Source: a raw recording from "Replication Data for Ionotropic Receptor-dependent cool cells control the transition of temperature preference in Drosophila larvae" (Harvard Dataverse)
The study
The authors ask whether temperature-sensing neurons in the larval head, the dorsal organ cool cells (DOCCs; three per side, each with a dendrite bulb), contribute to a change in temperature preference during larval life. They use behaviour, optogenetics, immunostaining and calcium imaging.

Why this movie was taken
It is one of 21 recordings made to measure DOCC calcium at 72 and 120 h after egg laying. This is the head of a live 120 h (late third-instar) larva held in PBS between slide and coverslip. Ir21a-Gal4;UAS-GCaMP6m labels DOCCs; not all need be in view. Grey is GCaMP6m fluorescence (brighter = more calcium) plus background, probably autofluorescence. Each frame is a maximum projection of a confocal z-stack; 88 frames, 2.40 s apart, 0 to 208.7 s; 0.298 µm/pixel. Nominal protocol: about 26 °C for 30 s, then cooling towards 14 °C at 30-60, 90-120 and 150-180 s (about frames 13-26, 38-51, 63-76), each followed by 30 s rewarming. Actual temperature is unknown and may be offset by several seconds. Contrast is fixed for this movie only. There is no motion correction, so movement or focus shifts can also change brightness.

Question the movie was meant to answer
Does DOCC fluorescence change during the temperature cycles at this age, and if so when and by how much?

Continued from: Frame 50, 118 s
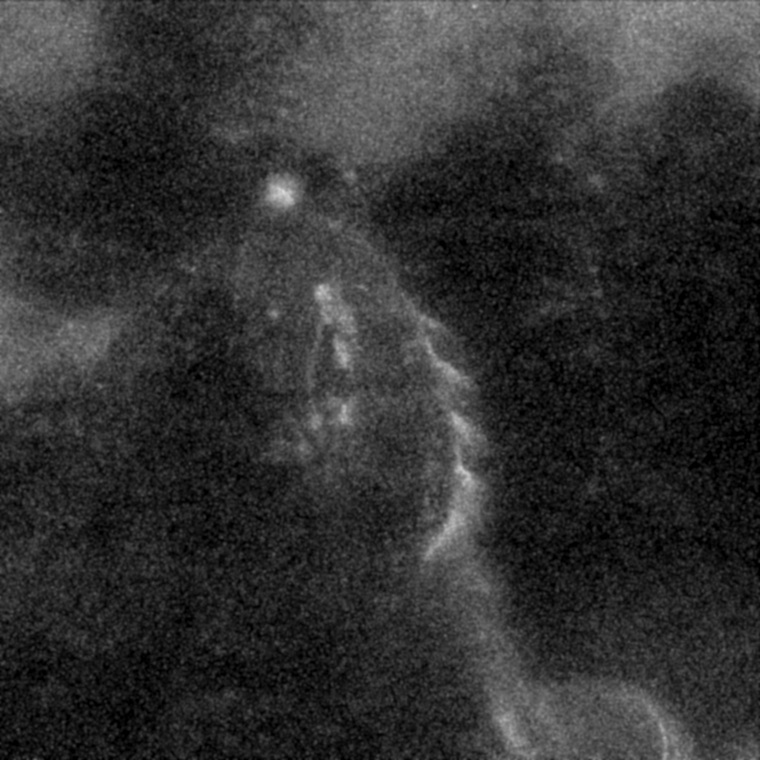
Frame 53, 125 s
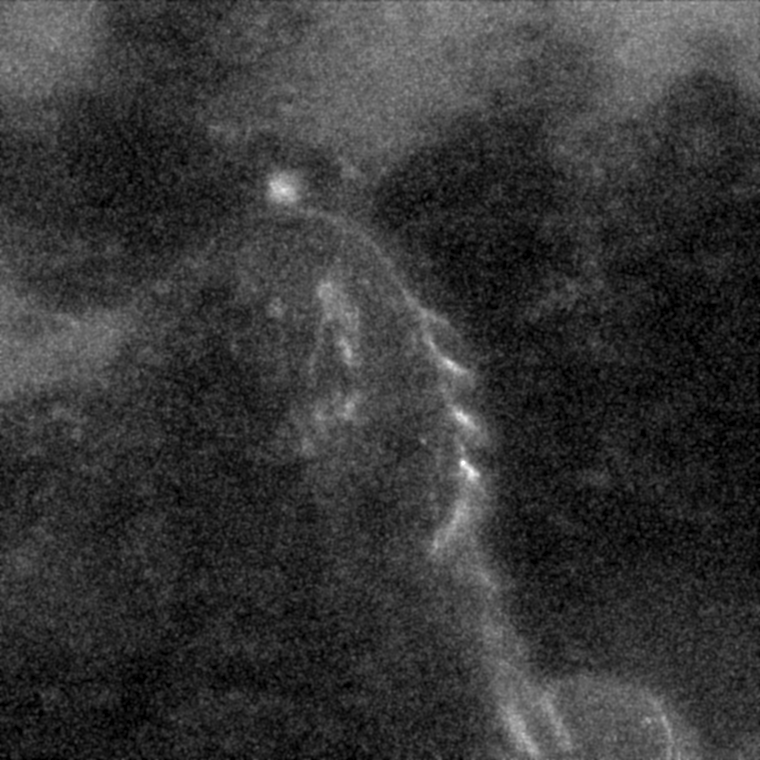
The cool cell may be beginning its calcium fall in the first seconds of nominal rewarming. The knob, the likely dendrite bulb, dims by about a fifth between 120 and 125 s. The cell body drops slightly, and the thin process, still traceable at 122 s, is weaker by 125 s. The head tip moves less than 1 µm sideways, so movement is not the cause. The first rewarming also showed a delay before the process was lost, which fits thermal lag, slow calcium clearance and GCaMP decay.

The view itself changes at the same time. From 120 s the regularly spaced folds along the flank brighten into short, sharp ridges, the arch's edge becomes a continuous line, and the field brightens even outside the animal. This is the return of the warm focus; the folds are probably autofluorescent cuticle rather than neurons. Because it overlaps the neuron's early dimming, focus could account for some of that loss, and this interval alone does not separate them.

The compact apical structure stays about a third below its level at the start of the movie, lagging behind the field, probably because the head tip is still bent.

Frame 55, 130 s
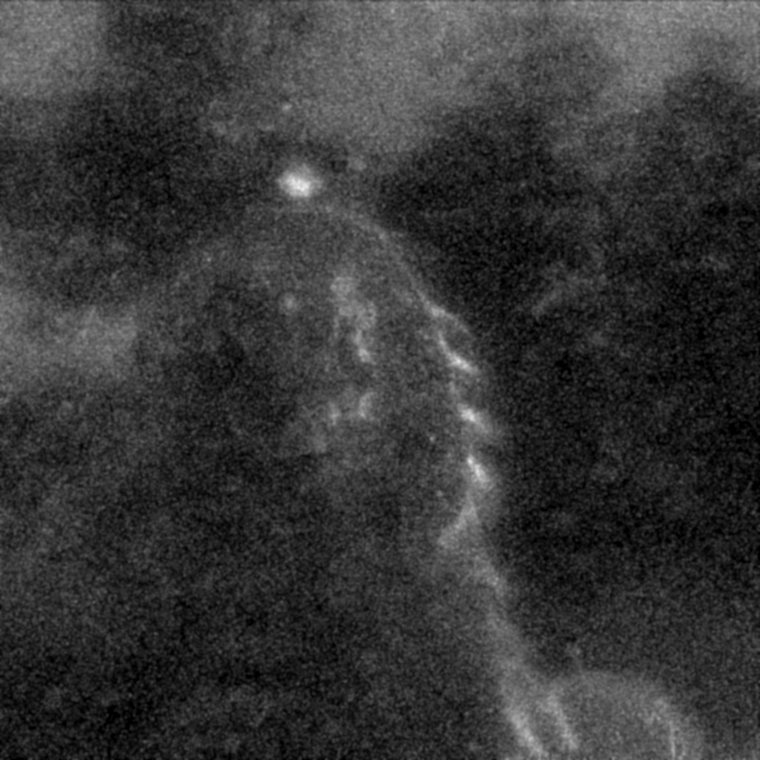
The cool cell's calcium appears to be falling about 10 s into the second nominal rewarming. The thin process loses contrast and is hard to trace by 130 s, and its knob has dimmed by nearly 40% since 120 s. The cell body has changed little. The dendrite therefore fades first, which calcium could do, although part of the loss may be a change of depth, since the head moves again.

The compact structure shifts about 3 µm toward the flank between 127 and 130 s, the inner patches equally far and the flank folds less, as in earlier probable muscle bends. The compact structure changes from a round spot to a wider, oblique band under its dim cap and becomes slightly brighter. Since warming lowers DOCC calcium, this is the wrong direction for a cool cell. It fits the head tip swinging back toward its earlier position and focus.

The arch's edge and folds, crisp at 127 s, soften a little by 130 s. The field as a whole has reached its warm level, so from here any further dimming of the neuron will be easier to separate from focus.

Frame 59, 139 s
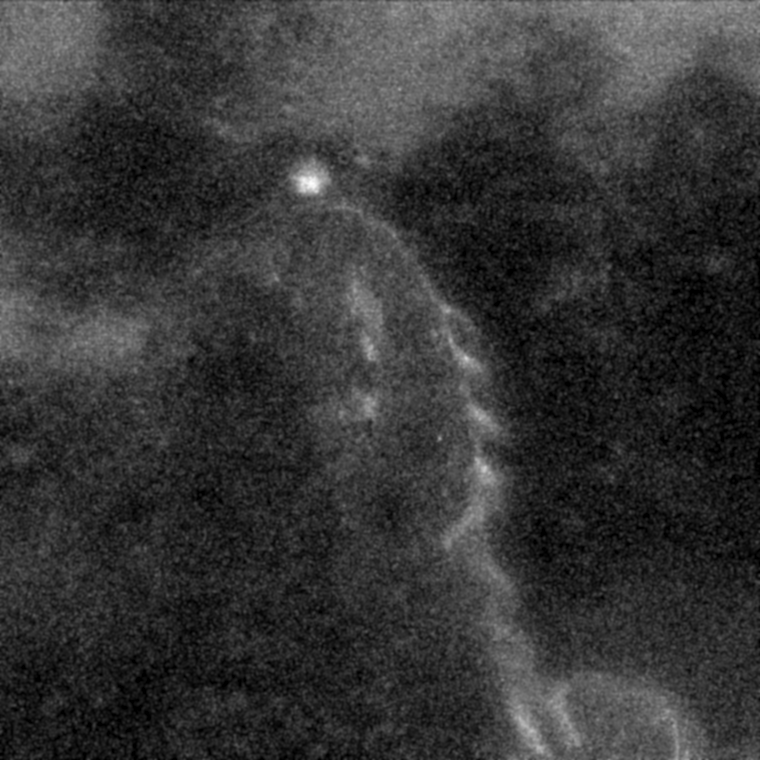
The cool cell's calcium falls through the second nominal rewarming. Between 130 and 139 s the cell body at the base of the thin process loses about a quarter of its brightness, the process sinks to background and the fainter spot farther back dims with it. The deep patch nearest the flank and the short segment hold their level. From 134 to 139 s the head tip moves less than 0.5 µm, the field is nearly steady and the compact apical structure stays within about 1%, so neither movement nor a general focus shift accounts for the loss. This repeats the delayed fall of the first rewarming.

Before that, the tip moves about 3 µm toward the flank by 134 s, probably by muscle pull. The small spot inside the arch is clear at 130 s and nearly lost by 132 s, during that movement, so it may simply have left the imaged depth.

The compact structure returns from an oblique band to a rounder spot and settles at about four fifths of its starting level. Its core is barely clipped now, so its steadiness is real. It does not share the neuron's fall, which supports treating it as surface tissue rather than DOCC bulbs.

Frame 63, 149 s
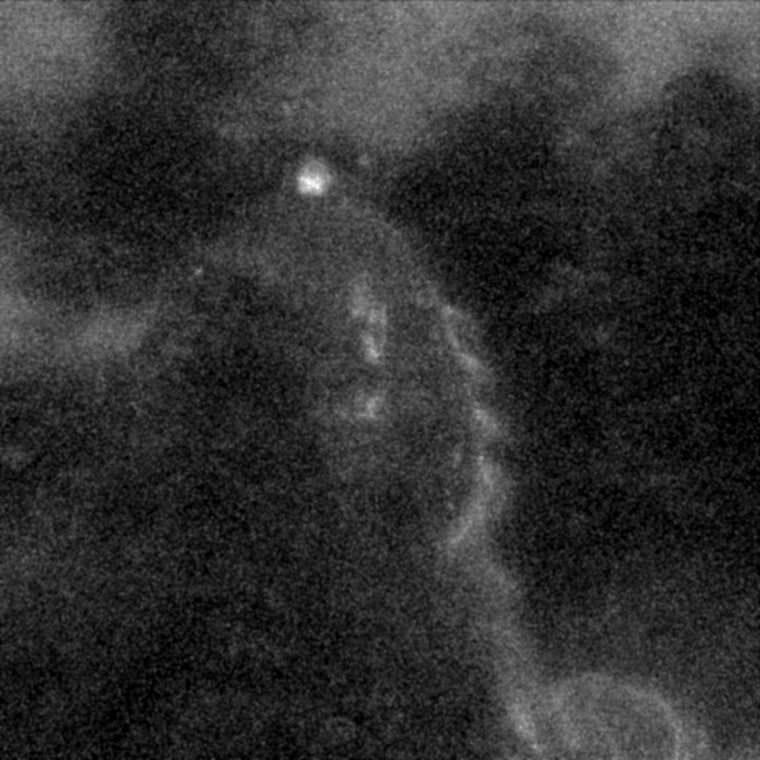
The cool cell is back at its quiet level by the end of the second nominal rewarming. From 142 to 149 s its cell body is faint and steady, about where it stood before the second cooling, and no thin process can be traced. The neighbouring deep patch and the short segment remain, which shows that the tissue around it is still in view. The calcium cycle of rise in cooling and delayed fall in rewarming has therefore run twice.

The head is nearly still, its tip shifting by less than 1 µm. The view changes only at the end: the compact apical structure holds about four fifths of its starting level to 146 s and slips slightly by 149 s, when the field darkens by about a fifth, outside the animal as well as inside. The flank folds lose sharpness from about 144 s and the arch's edge is nearly lost by 149 s.

The same darkening came with the first two coolings, so the cooled focus is probably returning just as the third cooling is due. The neuron has not brightened with it, so the shift by itself does not bring the cell body and process into view.

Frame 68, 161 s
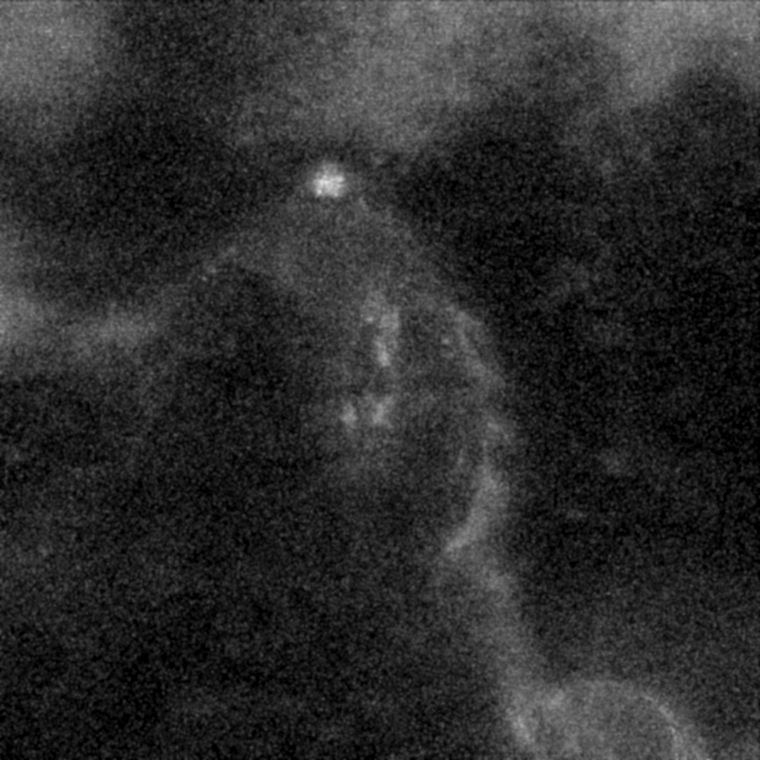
The cool cell starts its third calcium response, this time with little else changing. The cell body stays at its quiet level from 151 to 158 s, then between 158 and 161 s brightens about 1.7-fold in a single frame, about 11 s into nominal cooling. The patch beside it and the short segment do not brighten with it, and the head tip moves less than 2.5 µm.

Focus is an unlikely cause. The field had darkened to its cooled level by about 154 s, and the compact apical structure had dimmed to about two thirds of its starting level; both then stay steady to 161 s. The neuron brightens several seconds after that shift has finished. DOCCs in other larvae of this series begin their third response at nearly the same time. The lag behind the view shift is longer than in the earlier coolings, perhaps because the cell starts from a more suppressed state or the sample is warmer.

The tip creeps almost 5 µm toward the flank from 149 s, fastest at the end, while the flank hardly shifts, so head muscles are probably bending it slightly. The compact structure's dimming and spreading follow focus and tilt.

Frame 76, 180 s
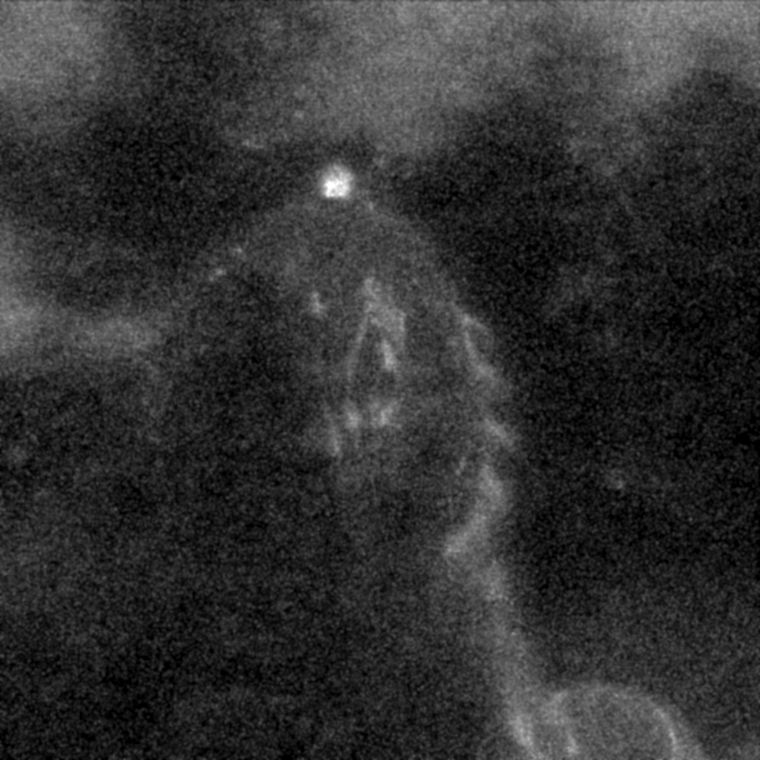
The cool cell gives its clearest calcium response in this third nominal cooling. The thin process emerges at 163 s, joining the knob to the cell body that had lit up at 161 s, and is two to three times its quiet contrast. The cell body holds at about 1.8 times its pre-cooling level to 180 s. A spot farther back brightens from 163 s and more than doubles by 168 s, with a faint strand of its own, so a second DOCC is probably responding. The third deep spot, nearest the flank, stays much the same and is not shown to be a cool cell.

From 163 to 178 s the head tip drifts less than 3 µm, while the field and the compact apical structure are almost constant, so this sustained response is not a by-product of movement or focus.

The compact structure stays at about two thirds of its starting level until 178 s, then jumps to 90% by 180 s. In the same frame the field brightens, the flank folds sharpen and the small spot inside the arch reappears, while the neuron does not jump. As at 60 s, this is the warm focus returning, not a late cooling response.

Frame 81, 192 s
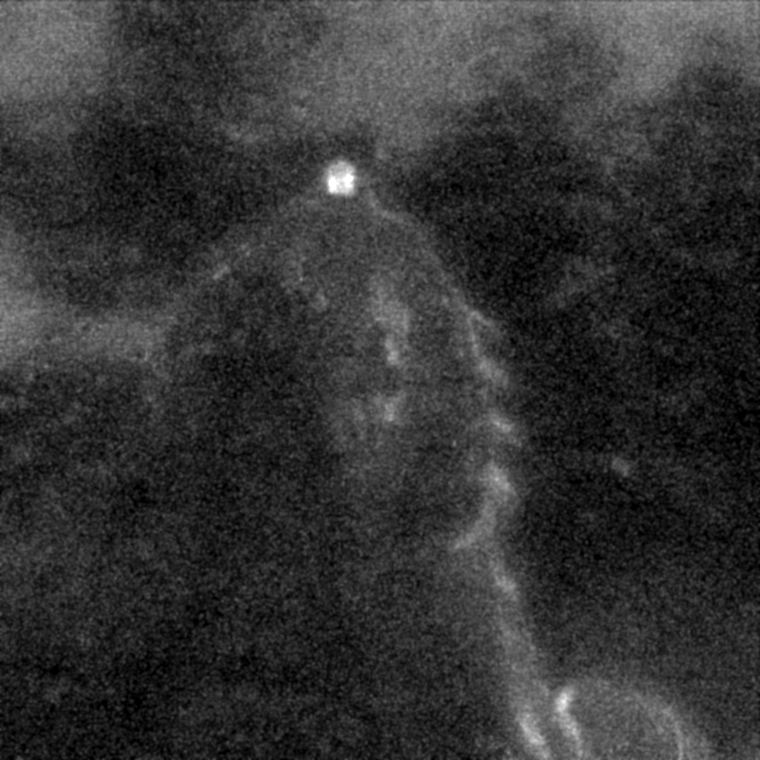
The cool cell's calcium falls in the third nominal rewarming. The thin process weakens from 185 s and is lost by about 190 s. The cell body at its base falls from about 1.8 times its pre-cooling level to only slightly above it by 192 s, with the half-way point near 187 s, and the spot farther back fades with it. The short bright segment and the deep patch nearest the flank persist, so the loss is selective.

The view is nearly constant meanwhile. The compact apical structure stays within a few per cent from 182 s, the head tip drifts less than 2 µm, and the field brightness has levelled off by about 185 s. The arch's edge sharpens early, with the focus shift at 180-182 s, but the neuron's dimming comes later and continues after that shift has finished. Focus and calcium are therefore separable here.

This delayed fall has now followed all three coolings. The compact structure, bright and two-lobed under its dimmer cap, is back at its starting level, partly clipped, and does not take part; the small spot inside the arch appears and fades on its own schedule.

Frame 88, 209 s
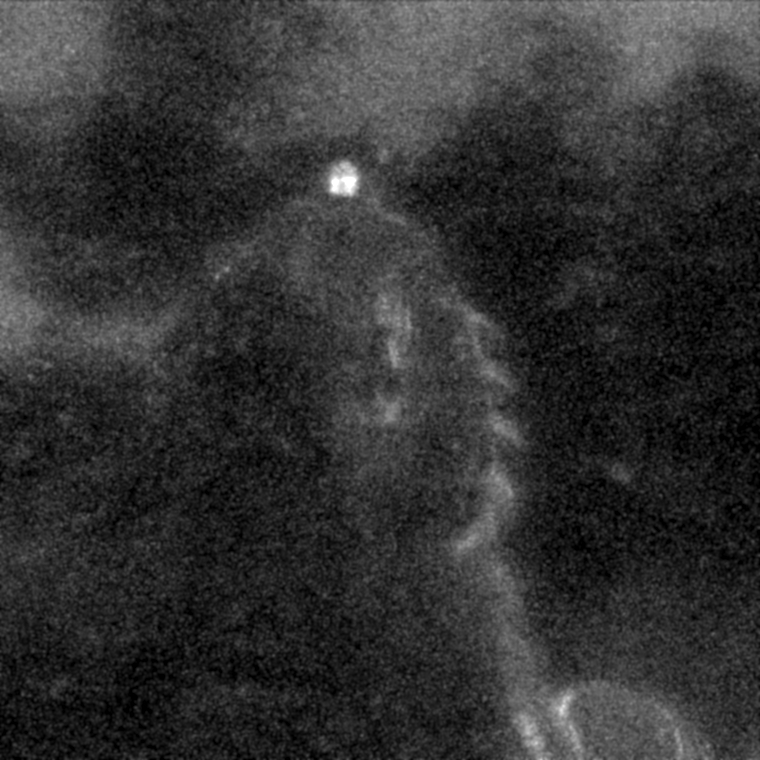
The cool cell stays quiet to the end of the third nominal rewarming. From 194 to 209 s its cell body remains faint, at about its level before the third cooling, and no thin process returns. The neighbouring patch and short segment persist, and the head tip shifts by less than 1 µm. The compact apical structure holds its starting brightness within about 5%, two-lobed under its dim cap.

Across three cycles, the inner neuron repeats one sequence: its cell body and dendrite brighten in cooling, at about 29, 91-96 and 161-163 s, and fade 7-14 s or more into rewarming. The brightening is roughly 1.5-, 1.6- and 1.8-fold above the level just before, although focus limits how exactly that can be read. This is most simply a DOCC calcium response, and it shows that at least one cool cell still responds to cooling in this late third-instar larva.

The compact structure does the reverse, losing about a third of its signal in cooling and regaining most or all of it in warming, together with the whole field. It is therefore best explained as a surface structure that follows focus.

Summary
Drosophila DOCCs are head sensory neurons. Other work shows that cooling depolarises them through Ir21a, Ir25a and Ir93a and raises their calcium, which GCaMP6m reports as brighter fluorescence; warming reverses this. Here the structure that behaves like a DOCC lies inside the head: a deep cell body, a process about 40 µm long and a terminal knob, probably the dendrite bulb. It matches the DOCCs of other larvae in this series in form and timing. It brightened in each cooling and faded in each rewarming. A second deep spot probably responded too, while neighbouring patches changed little.

The bright, compact structure at the apex is probably a surface sensillum, not DOCC bulbs. It dimmed by about a third in every cooling and recovered fully, or to about 80% in the second cycle, in warming, together with the whole field, including areas outside the animal. That opposite phase is best explained by temperature-linked focus.

The living head also moved. It jolted at 29-31 s, its tip swung about 18 µm between 96 and 103 s and partly returned by 108 s, probably through muscle contraction.

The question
Yes, DOCC fluorescence very probably changes with the temperature cycles. The cell body rose at about 29 s (frame 13), 91-96 s (frames 39-41) and 161 s (frame 68), to roughly 1.5, 1.6 and 1.8 times its preceding level, and stayed up through each cooling. It fell half-way by about 72, 132 and 187 s, some 7-14 s into nominal rewarming. The third response is the cleanest: it began about 7 s after the field had finished darkening, with little head movement. The first coincided with the focus shift and a head jolt, so its size is less secure. All sizes are approximate because focus, background and contrast affect them, and the actual temperature is unknown. The jumps of the compact structure at 60 s (frame 26) and 180 s (frame 76) are focus returning as rewarming begins. One larva cannot show whether the response differs from that at 72 h.

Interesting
1. The neuron's rise lagged the darkening of the field by almost nothing, then about 5 s, then about 12 s across the three cycles. Other larvae in the series also start their later responses late. A cell suppressed by warming, an absolute temperature threshold or a warmer sample could each cause this. Confidence in the lag is moderate, in any cause low. Record temperature with a thermistor beside the head, and vary the rewarming length.

2. The compact structure and the neuron change in opposite directions. Another 120 h larva shows the same opposition between surface structures and DOCC cell bodies. Confidence that focus drives the surface signal is fairly high. Fixed beads beside the larva, a calcium-insensitive red marker in the DOCCs and Gal4-free larvae would test this.

3. The largest head movements fell within the first two coolings (29-43 and 96-118 s), but the third cooling was nearly still and smaller movements occurred at 19-22 and 127-130 s. Cooling might provoke bending, with habituation, but confidence is low. Film more larvae, with constant-temperature controls and Ir21a mutants.

